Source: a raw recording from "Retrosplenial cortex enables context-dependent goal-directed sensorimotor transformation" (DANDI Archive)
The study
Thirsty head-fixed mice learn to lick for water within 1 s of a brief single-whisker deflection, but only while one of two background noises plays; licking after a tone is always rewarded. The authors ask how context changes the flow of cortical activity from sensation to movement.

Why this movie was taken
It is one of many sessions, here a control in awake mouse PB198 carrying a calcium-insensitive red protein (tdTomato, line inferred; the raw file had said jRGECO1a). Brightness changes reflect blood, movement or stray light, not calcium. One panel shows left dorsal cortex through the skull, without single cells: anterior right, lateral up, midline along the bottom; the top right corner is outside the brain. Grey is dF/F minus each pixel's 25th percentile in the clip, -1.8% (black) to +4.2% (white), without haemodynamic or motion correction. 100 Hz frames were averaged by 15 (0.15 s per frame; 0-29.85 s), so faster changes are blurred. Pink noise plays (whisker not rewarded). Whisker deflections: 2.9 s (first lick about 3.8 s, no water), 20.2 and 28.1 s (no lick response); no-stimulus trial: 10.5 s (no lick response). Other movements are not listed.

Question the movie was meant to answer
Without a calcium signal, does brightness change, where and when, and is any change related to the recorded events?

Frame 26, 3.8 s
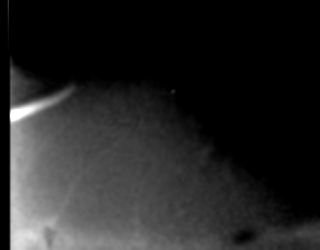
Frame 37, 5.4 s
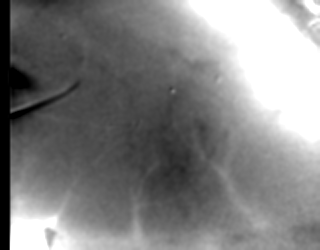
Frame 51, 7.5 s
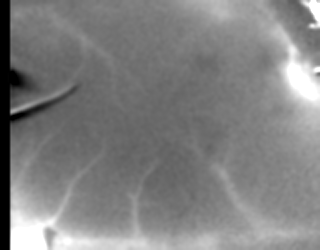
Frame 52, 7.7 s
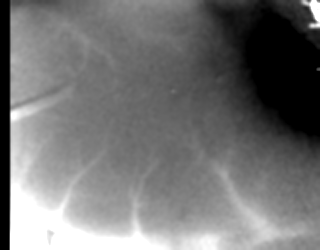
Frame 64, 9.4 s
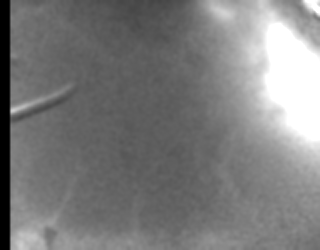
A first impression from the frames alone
Presumed veins brighten slowly while nearby cortex darkens, peaking later than the patch. Frames: several branching lines become bright around and beside the dark patch, with greatest contrast near 6.1 s, about 0.7 s after the patch is darkest. They include a posterolateral curve far from the patch. Established: deoxyhaemoglobin absorbs red emission more than oxyhaemoglobin does, and draining veins can lose blood at movement onset. Inference: venous oxygenation or emptying. The wide distribution suggests a more general venous change than drainage of the patch alone. A held brain displacement from about 5.4 to 7.5 s is a confound.

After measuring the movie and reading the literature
Draining veins brighten in four calcium-blind recordings
In brain recordings from three mice whose fluorescence does not report nerve activity, veins draining toward the midline sometimes brightened for seconds relative to nearby tissue, most likely from a change in their blood that this method cannot specify.

First, what counts against the idea. One wavelength cannot separate oxygenation from blood volume, no body movement was recorded, and raw fluorescence was not available for registration. The mechanism is therefore untested.

What is seen is firmer. In cortex expressing a calcium-insensitive red protein (tdTomato, inferred), all six traced vessel segments brighten relative to flanking tissue, chiefly from about 5 to 8 s, peaking at 0.3-0.7 dF/F points. To avoid measuring a vessel in the frames used to find it, I traced the tree in one movie of this mouse and measured it in the other. Both directions gave single bright ridges, 98% positive, without dark edges. A sideways shift or blur should leave dark edges. Displacement does affect the earlier, briefer brightenings.

Episodes appear in four of four standard tdTomato movies from three mice: ten by raw contrast, seven after removing shared global brightness. One mouse, PB195, is weak, since global brightness explains 75% of its vein contrast. The laser and calcium movies could not be judged.

The first reader's 'slow' and '0.7 s later' need correction. The raw trace drops by half in one 0.15 s frame; only the corrected part decays smoothly. Most veins peak 0.15-0.6 s after the patch is darkest against its surround, or 0.75-1.05 s after its absolute minimum, in one event.

The most likely explanation is vascular, about 80%. In the second movie of this mouse a lateral tree, presumed arterial, darkens while veins brighten. I give this less weight than before: it is clear in only one of four movies, and its depth overlaps selections from quiet periods, though it is far more extensive. Oxygenated venous blood is plausible, about 50%; venous emptying is the main rival. Movement as trigger is inferred: correlation with image motion is weak.

Processing could contribute. Averaging 15 frames could turn jitter into blur, but blur should leave side lobes. Subtracting a fixed 25th percentile cannot create changes over time, but makes zero arbitrary, so 'brighter' means brighter than that pixel's usual low level. Light smoothing widens lines. Thirty-second excerpts cannot give event rates.

The nearest paper opened, PMC11931294, already reports early haemoglobin loss in midline draining veins at locomotion onset. What remains new is the appearance in a fluorescent control and one unreplicated case of different timing between veins. The source-paper passages read do not discuss it. Its practical use is a caution about slow signals near veins.

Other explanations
1) Pressure-driven or active venous emptying, without oxygenation change (about 30%). For: brief early brightenings, precedent PMC11931294. Against: in rec_16214361 veins darken slightly first (-0.09 to -0.14, f135-137, during motion), then brighten.
2) Displacement or focus change as sole cause (about 10%). For: marker offset over 5.4-7.5 s, flip at f52, antisymmetric parts at f29. Against: symmetric ridges without lobes; the marker stays near 0.6 to f66 while veins fade. Limitation: the blur and shift templates came from the signal because raw F was unavailable.
3) Additive stray light over dark veins as sole cause (about 10%; higher for PB195). For: r=0.81 frame to frame; 75% of variance in PB195. Against: in the main movie the anterior-trunk/global ratio ranges from -0.06 to 2.19 during comparable frames, and global brightness explains 27% of pooled contrast.
4) Drainage of the patch alone (about 5%). Against: posterior and posterolateral veins take part. A local share remains possible because the adjacent branch fades first.

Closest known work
NEAREST: PMC11931294 (opened, long passages), Eyre et al. 2025. Same: awake head-fixed mice, large midline draining veins, absorption falls. Differs: locomotion measured, four-wavelength HbT, venous loss precedes the arterial rise; here one-wavelength tdTomato, seconds-long brightening in several veins, no locomotion record. New: only that this shows as bright veins in calcium-insensitive transcranial imaging, with vein-specific timing in 1 event.
PMC6893036 (passages): locomotion raises oxygenation in parenchyma, arteries and veins; spectroscopy, not a fluorescent control.
PMC12119086 (passages): haemodynamic occlusion in GFP controls, about 1% at locomotion onset; green protein, no draining-vein map in the passages read.
PMC4181491 (abstract, opened whole): most dural vessels constrict during locomotion while pial veins dilate slowly. Counts against simple pial emptying; fits if some lines are dural.

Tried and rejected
Opposite artery-vein sign as a general finding: rejected; clear in 1 of 4 movies, and held-out depth overlaps quiet-window selections. Movement coupling: lagged correlations at most 0.41, not established. Patch timing in rec_16214361: dip of -0.2 to -0.28 about 1.5-1.8 s before the vein peak, overlapping motion. PB197 f33 shape: 71% positive, saturated frame, not used as evidence. PB195 as strong replication: rejected, 75% of variance global. jRGECO1a mask fell on active cortex. Stimulus locking: rejected; the rec_16214361 episode starts before its stimulus. Searches on abdominal brain motion found nothing relevant.

